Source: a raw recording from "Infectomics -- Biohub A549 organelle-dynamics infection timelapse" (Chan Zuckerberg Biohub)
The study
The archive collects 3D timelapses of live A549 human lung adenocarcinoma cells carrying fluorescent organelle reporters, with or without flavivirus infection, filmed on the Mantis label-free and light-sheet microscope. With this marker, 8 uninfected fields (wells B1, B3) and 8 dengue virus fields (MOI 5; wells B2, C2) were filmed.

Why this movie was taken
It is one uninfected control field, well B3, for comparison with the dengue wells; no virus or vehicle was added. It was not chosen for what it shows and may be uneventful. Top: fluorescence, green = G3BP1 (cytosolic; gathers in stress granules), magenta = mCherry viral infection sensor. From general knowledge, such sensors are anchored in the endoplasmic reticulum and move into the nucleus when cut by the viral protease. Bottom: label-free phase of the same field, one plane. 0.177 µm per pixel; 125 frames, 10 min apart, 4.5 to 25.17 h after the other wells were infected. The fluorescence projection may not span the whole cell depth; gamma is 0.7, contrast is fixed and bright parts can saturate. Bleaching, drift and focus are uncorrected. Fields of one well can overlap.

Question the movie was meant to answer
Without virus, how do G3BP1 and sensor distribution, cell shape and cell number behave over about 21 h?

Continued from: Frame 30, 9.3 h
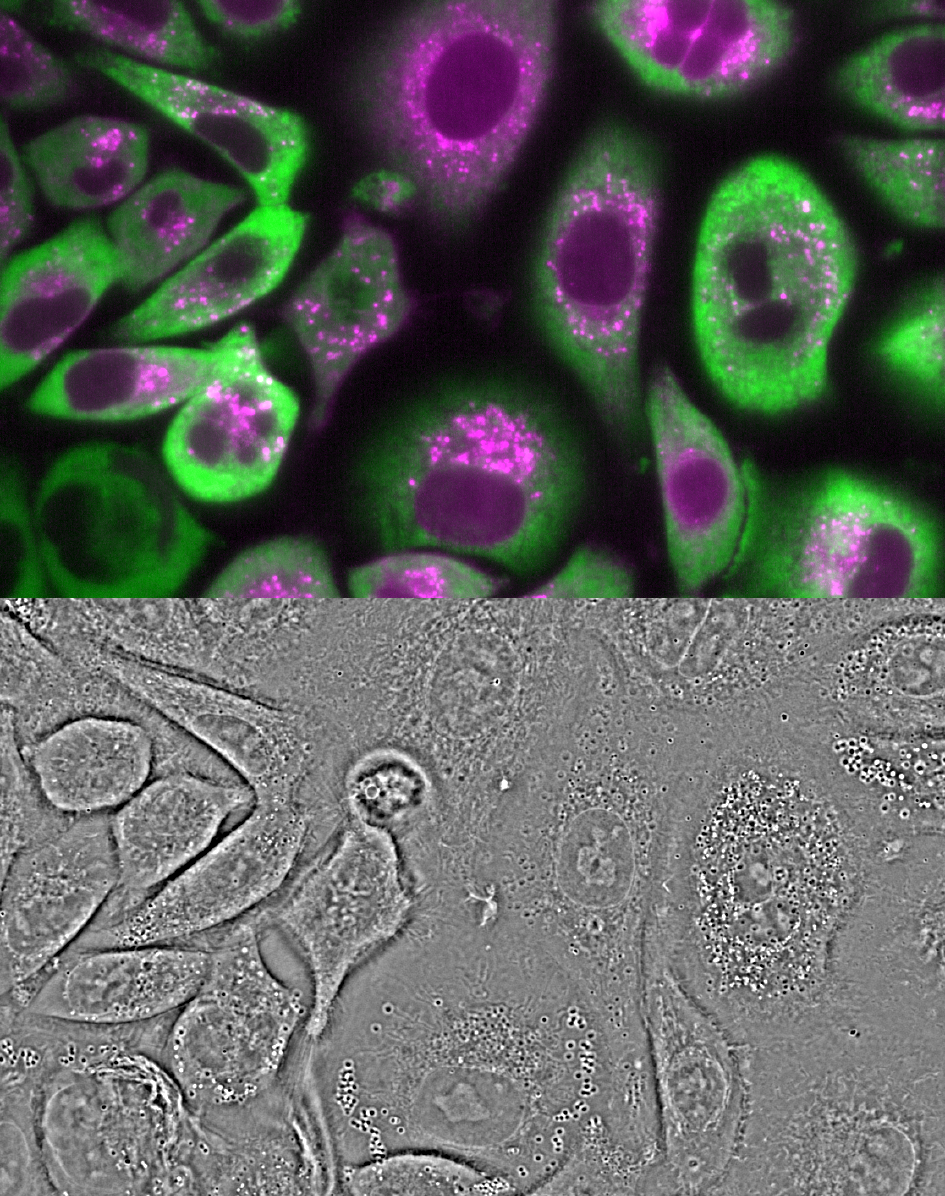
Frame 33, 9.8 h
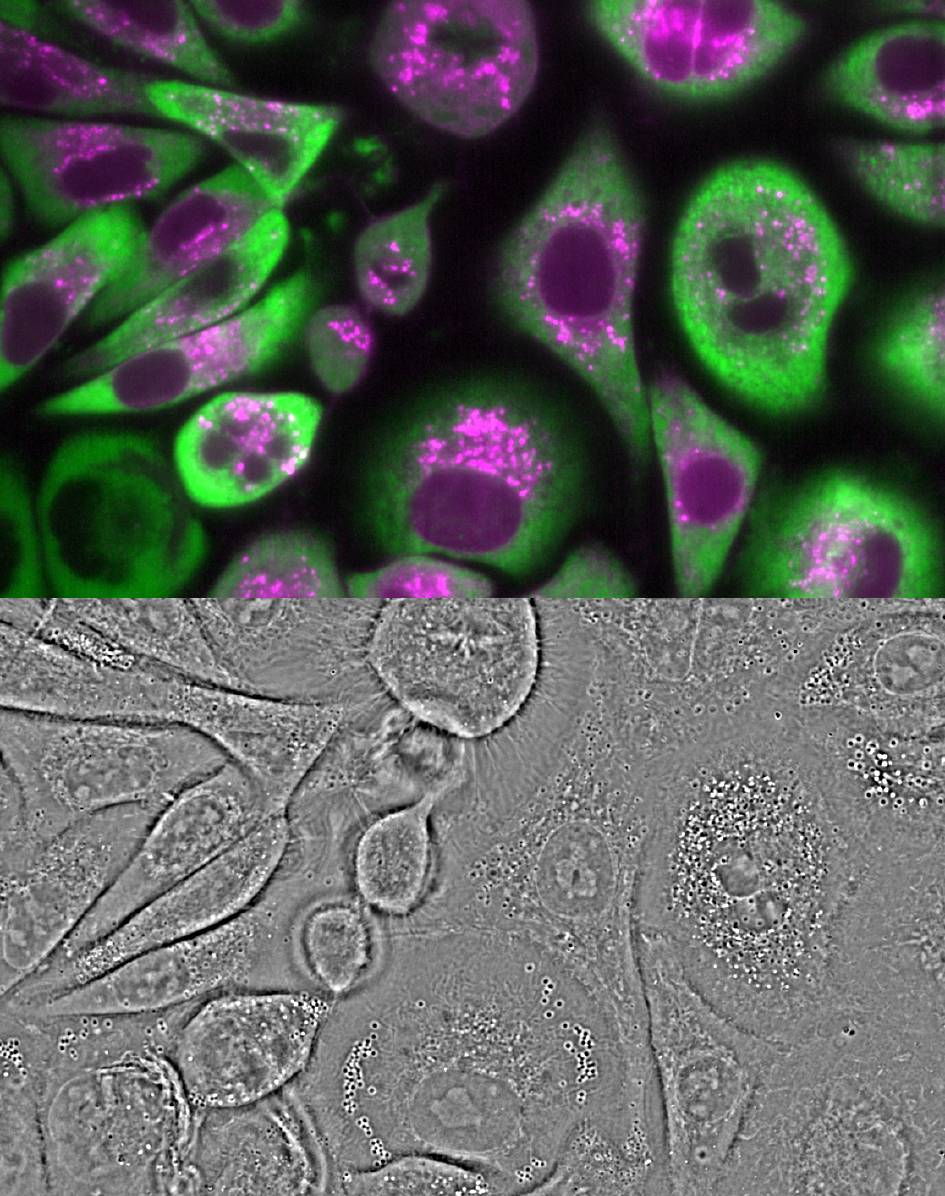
The polygonal cell has completed mitosis, ruling out the early death I left open. It rounded further by 9.5 h, was a furrowed dumbbell at 9.7 h and two separated daughters at 9.8 h, about 30 min after visible G3BP1 mixing. The upper daughter re-extends a process along its path, but neither yet shows a clear G3BP1-free nucleus, so barrier recovery lags behind that of the previous pair.

The large, mCherry-rich cell at the upper edge now enters mitosis. Its nucleus was sharp at 9.3 h; by 9.5 h the even nuclear mCherry had lost its boundary and puncta lay over the centre. By 9.8 h phase shows star-like, probably condensed chromosomes where both markers are low, and the cell is rounded on retraction fibres. This favours a soluble nuclear mCherry pool released at envelope breakdown, available for recapture later.

The two left-side daughters elongate with enlarging nuclei, and the multilobed cell detaches from its spindle neighbour. No stress granules appear.

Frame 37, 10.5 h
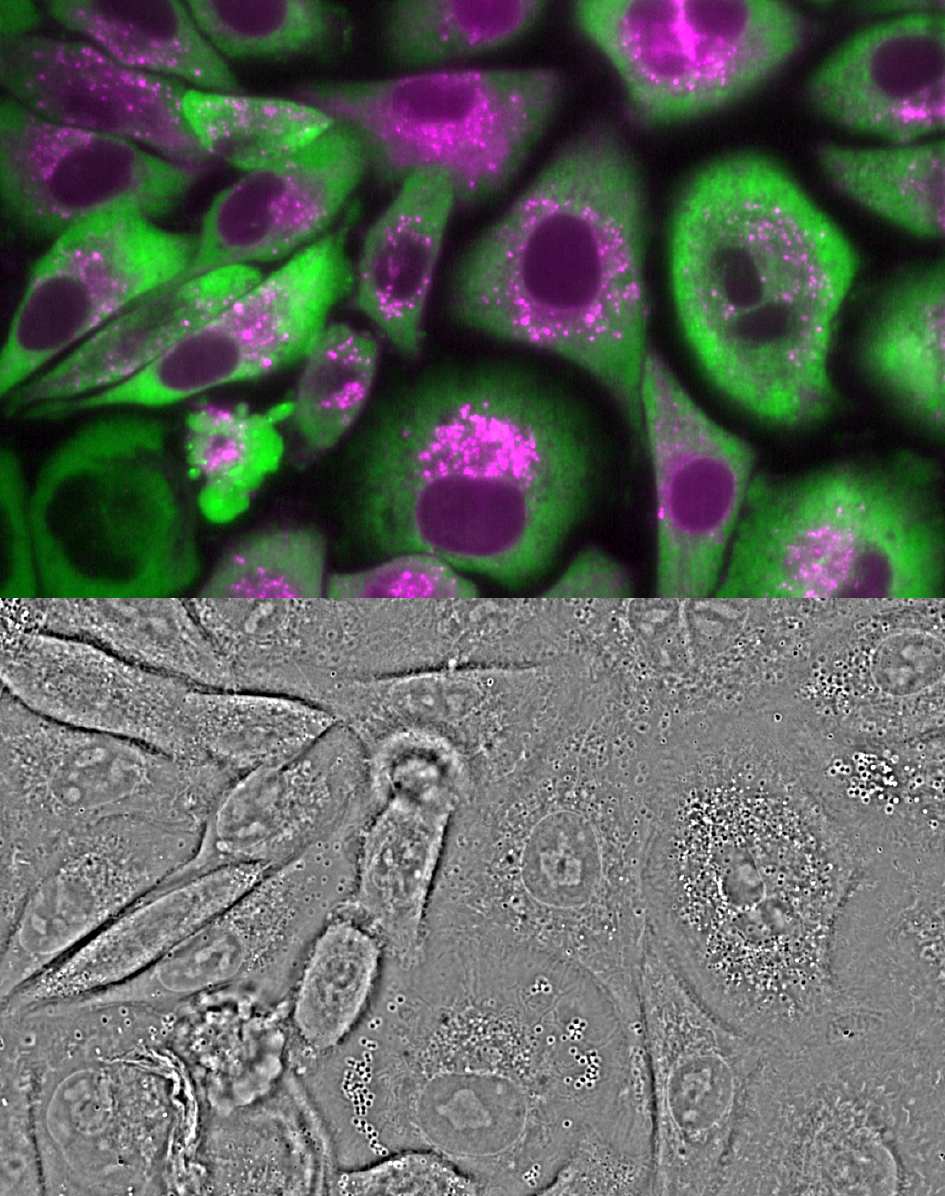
The compact, multilobed cell has collapsed into clustered blebs, probably by apoptosis. Its lobes still excluded G3BP1 at 10.3 h; by 10.5 h they are gone, and G3BP1 fills bright, irregular protrusions. Unlike the corner cell, it showed no mitotic stage first, although 10-min sampling could miss fast steps and later respreading would overturn this reading. The retained G3BP1 argues against immediate wholesale membrane rupture. The bright patches look like crowded cytosol in blebs rather than stress granules.

The mCherry-rich upper-edge cell has divided. It narrowed and blebbed at 10.0 h, had separated by 10.2 h, and its in-field daughter now has a G3BP1-free nucleus with even mCherry. This supports recapture of soluble sensor or fragments after mitosis, without virus.

Of the polygonal cell's daughters, the upper regains a clear nucleus by about 10.2 h; the lower respreads but still lacks a sharp one, so sisters recover unequally or its small nucleus is masked by overlying cytoplasm.

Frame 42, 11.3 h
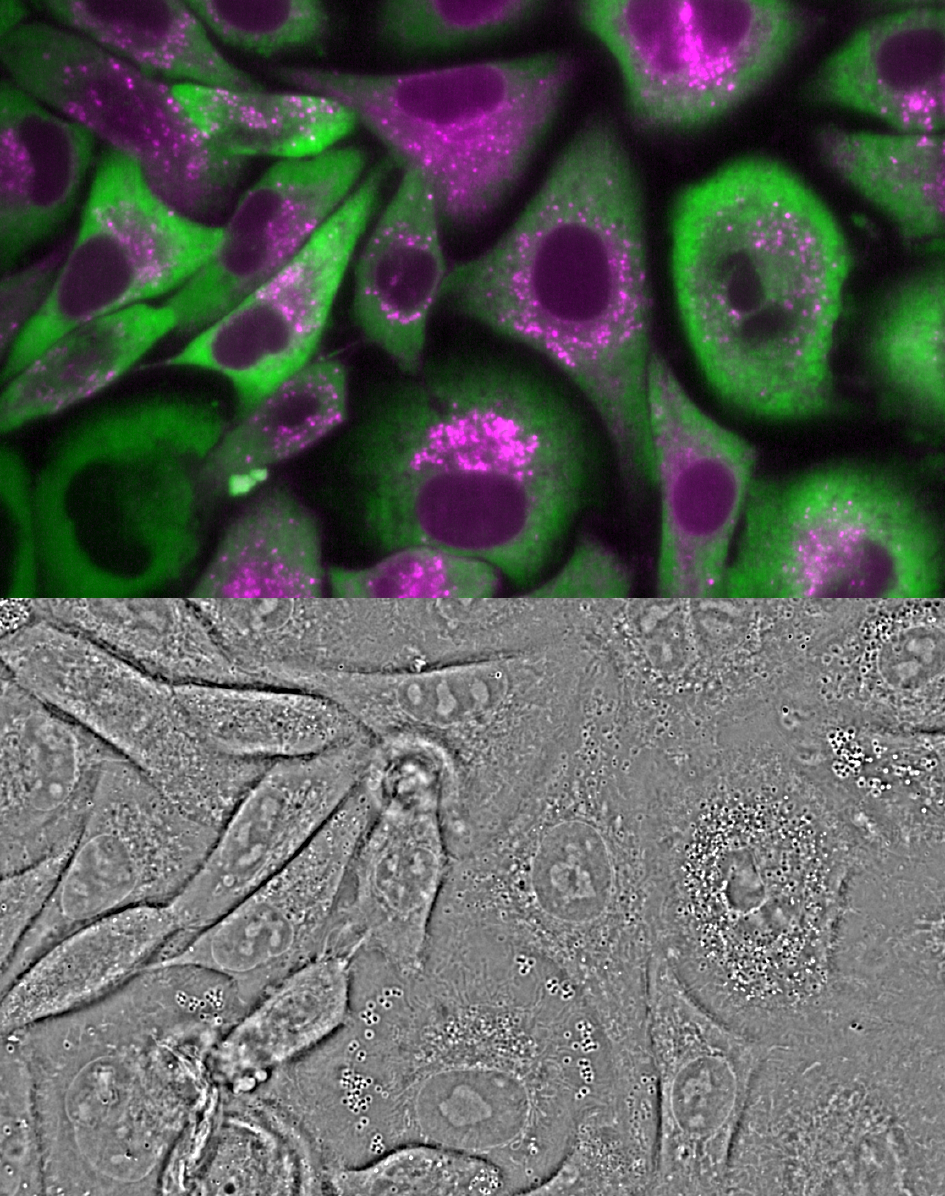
The multilobed cell did not respread as a dividing cell would, so its collapse was very probably death, most likely apoptosis. By 10.7 h it had broken into bead-like, G3BP1-filled blebs around clustered mCherry puncta. It shrank through 11.0 h, and at 11.2 h only one compact G3BP1-rich remnant was in view, without its puncta. The rest may have tumbled out of the light sheet, detached, leaked or been engulfed.

The polygonal cell's lower daughter elongates toward the remains from about 10.8 h and reaches them by 11.2 h, moving away from its sister. Epithelial cells can engulf apoptotic neighbours, but no bleb is clearly seen inside this one, so it may simply be spreading into freed space. Its nucleus now excludes G3BP1 clearly and is ringed by puncta, so its barrier has recovered, later than its sister's or after being masked.

The spindle pair separates, one cell sliding away along its long axis. Living cells near the corpse form no stress granules, and the sensor shows no new nuclear accumulation there, so this death provokes no visible spreading stress.

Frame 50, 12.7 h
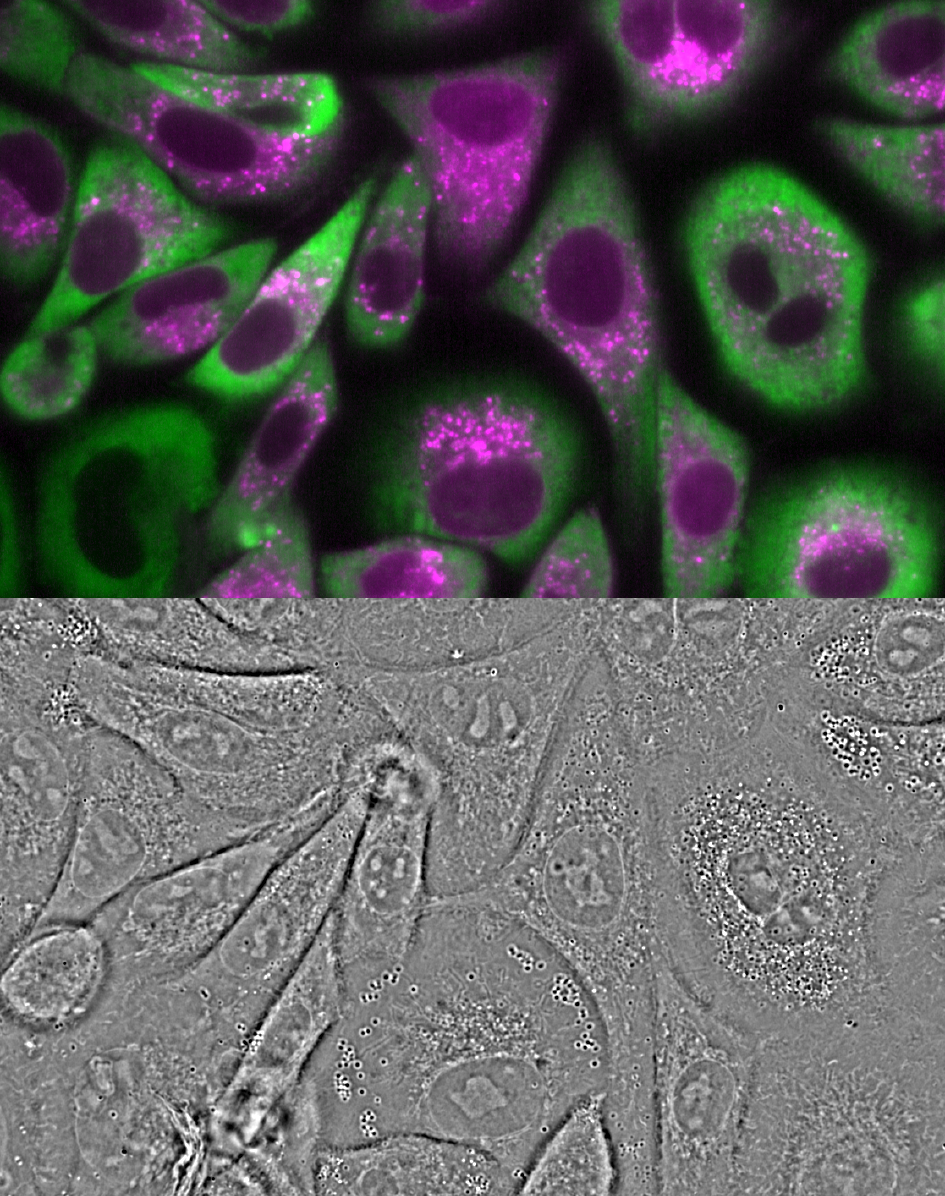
The G3BP1-rich cell that slid away from the spindle group rounds up, probably without entering mitosis. It is still elongated at 12.0 h, retracts to an oval by 12.2 h and is a compact, round body by 12.5 h. Through this change a smooth, G3BP1-poor centre ringed by mCherry puncta persists, probably the nucleus slightly out of focus. The separate, darker patch beside it at 12.7 h lacks both markers and sits against the cell edge, so it looks more like a vacuole or gap than chromosomes. Loss of adhesion fits best, though early death cannot be excluded.

The upper-edge daughters now look like one binucleate cell: no gap parts their cytoplasm, and by 11.8 h their puncta gather into a single cluster below the two nuclei, probably around shared microtubule-organising centres. Furrow regression or fusion would explain this, although overlap is possible. The right-hand binucleate cell's two nuclei become clearly resolved as overlying cytoplasm thins or moves.

The corpse still holds mCherry puncta, which reappear among G3BP1-filled beads by 11.7 h, so tumbling or focus had hidden them. The beads fade by 12.2 h and partly return at 12.7 h beside the elongating daughter's tip; uptake is not shown. Living cells show no stress granules.

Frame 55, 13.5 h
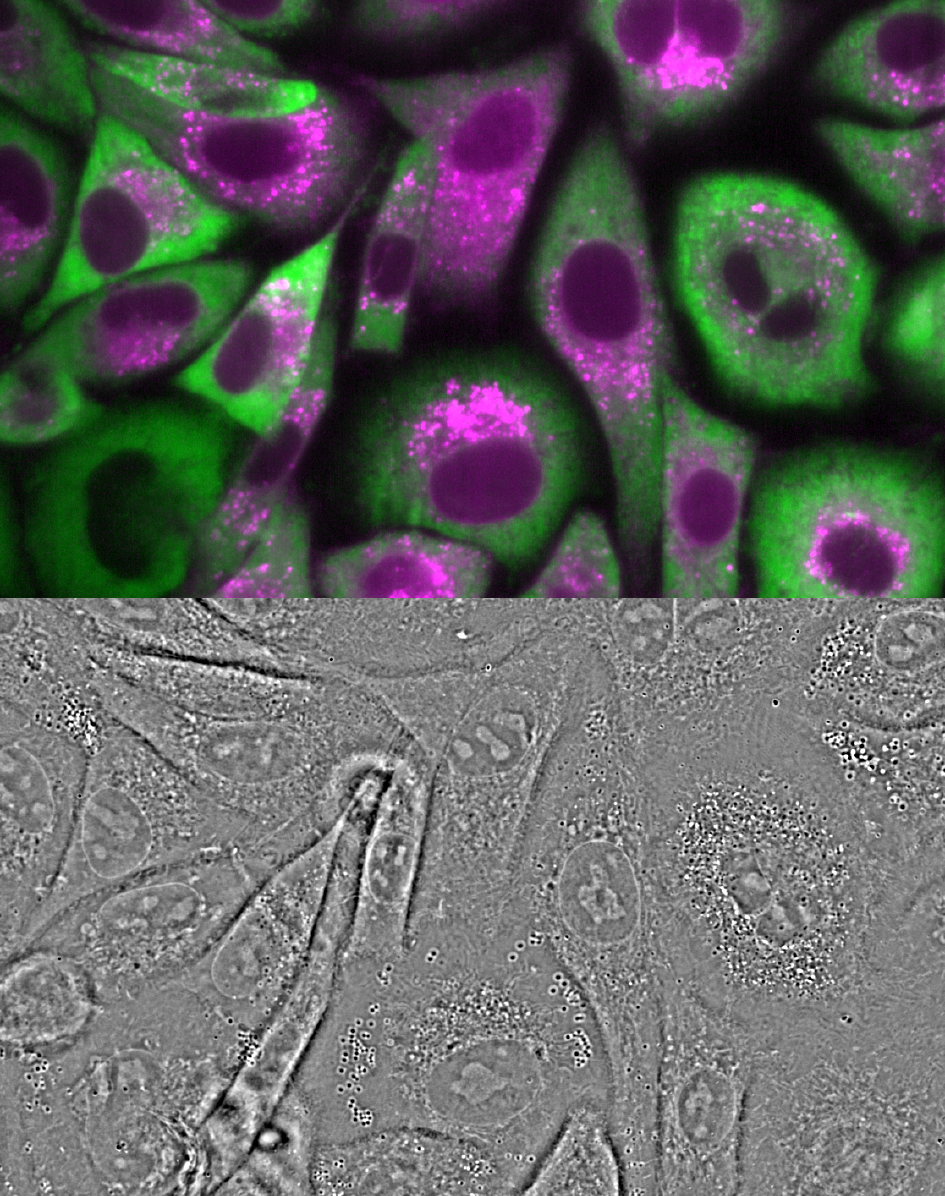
The rounded cell beside the spindle group is now flattening without a visible division, as expected for transient rounding. It stays round through 13.3 h with a smooth, G3BP1-poor centre ringed by puncta, probably its nucleus, next to a sharply bounded hollow without either marker. By 13.5 h its phase rim softens, its G3BP1 dims as if the cell were thinning, and it abuts its neighbour at the field edge. Nothing seen needs a mitosis to explain it: no plate, furrow or sister appears.

The corpse's G3BP1-filled beads persist until 13.0 h and are nearly gone by 13.2 h, while a refractile body remains nearby in phase. Leakage, degradation or movement out of the light sheet could explain this; engulfment is still not shown. The polygonal cell's lower daughter stretches across that area, its nucleus narrowing and its puncta spreading along its length.

The small spindle cell narrows while a blunt, G3BP1-filled, puncta-free end extends, probably an actin-driven protrusion that excludes organelles. Its edge is not a stress granule: living cells still show none, and their nuclei exclude G3BP1.

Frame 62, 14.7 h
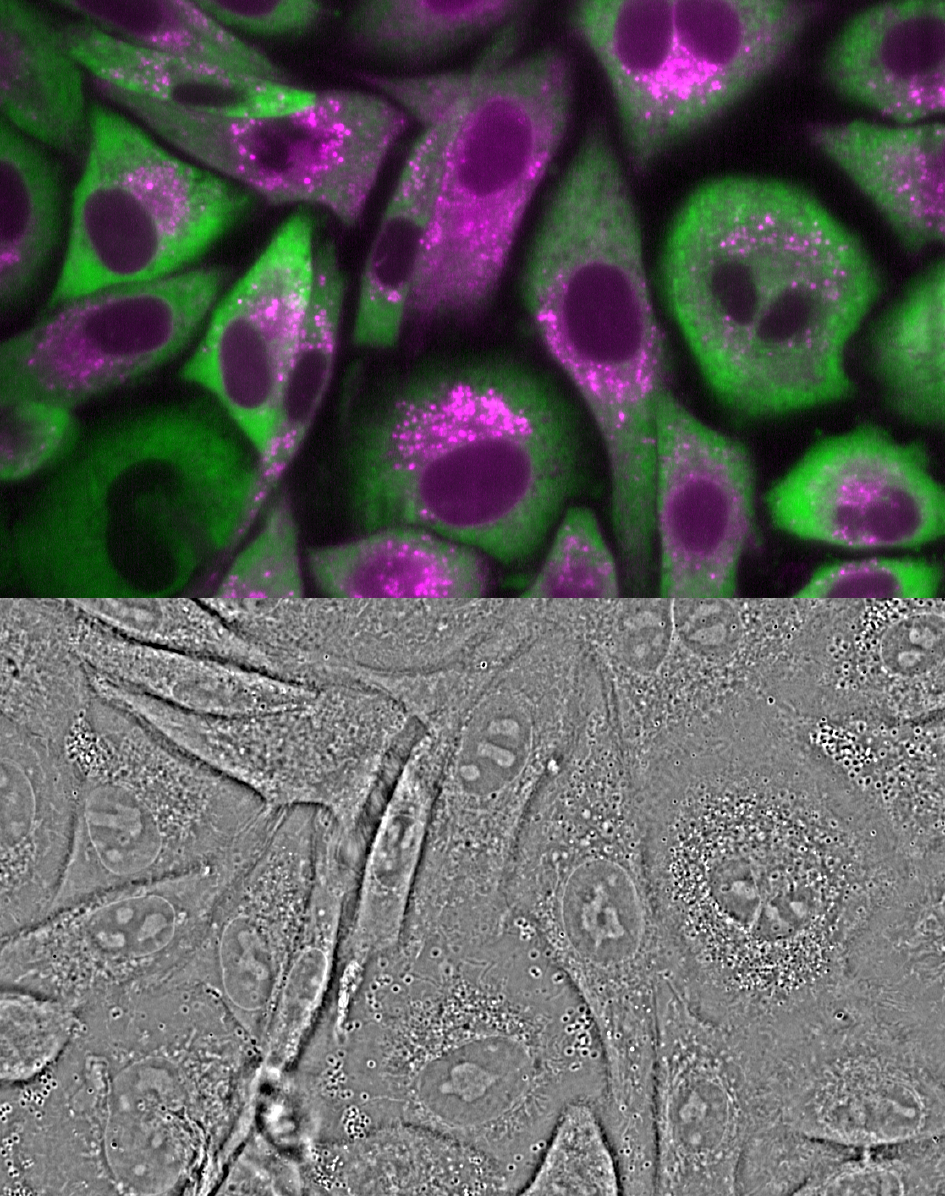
Proliferation continues: the large, G3BP1-rich cell with a perinuclear ring of mCherry puncta completes mitosis. It contracts while its nucleus is still clear at 13.7 h, and by 13.8 h it has rounded and G3BP1 surrounds an irregular dark patch, probably condensed chromosomes. By 14.2 h it is furrowed and blebbing, and by 14.3 h two daughters are respreading. The daughter mostly in view already excludes G3BP1 from its nuclear area, again pointing to rapid barrier recovery. Phase at 14.7 h shows a thin link between the sisters, possibly the midbody bridge awaiting abscission. Puncta overlying the nucleus probably explain its lobed look.

The mCherry-rich cell beneath the elongated upper-left pair now probably enters mitosis. Its nucleus is sharp at 14.5 h; by 14.7 h its boundary is lost around an irregular dark patch, and the cell is contracting.

The slender, puncta-rich cell slides its nucleus up alongside the G3BP1-rich spindle cell, whose pointed tip retracts to a blunt end by 13.8 h and re-forms by 14.5 h. G3BP1 forms no stress granules in dividing or interphase cells.

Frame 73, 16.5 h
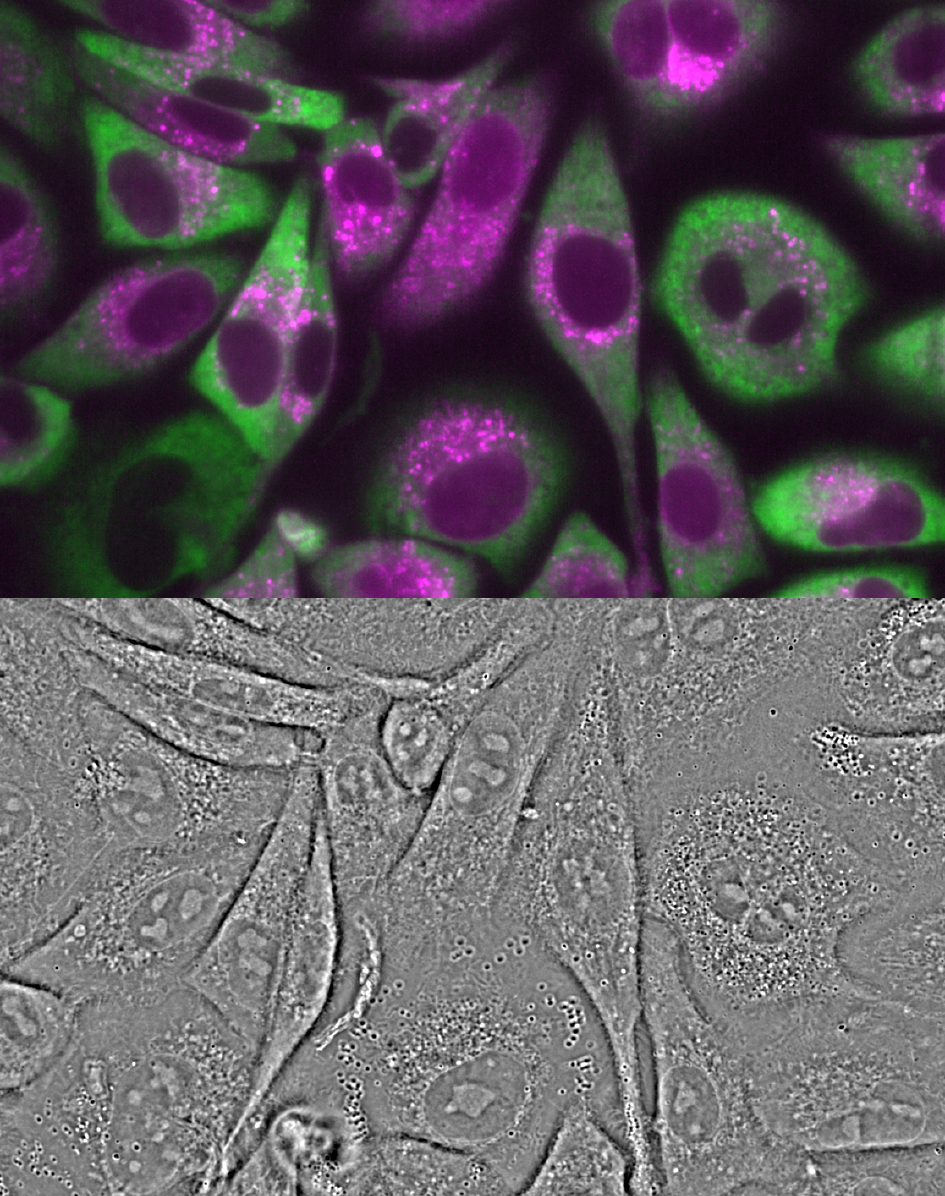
The mCherry-rich cell beneath the elongated upper-left pair completes mitosis, confirming its suspected entry. It is a sphere at 15.0 h and two daughters by 15.3 h. Respreading is unequal: the sister tucked under the pair is flattening by 15.5 h, while the other stays domed until about 15.8 h, then spreads into the gap beside the small spindle cell. By 16.5 h both nuclei exclude G3BP1, so both barriers have recovered.

That small spindle cell withdraws its blunt, puncta-free end between 15.8 and 16.2 h and contracts upward, possibly crowded by the arriving daughter. Its nucleus still excludes G3BP1, so this looks like retraction rather than mitotic entry. The tall central cell likewise tapers into a thin tail.

A compact remnant carrying both markers reappears at the corpse site from 15.0 h, fluctuating as it tumbles or changes focus, so its earlier disappearance was probably not complete leakage or degradation. Living cells show no clear stress granules.

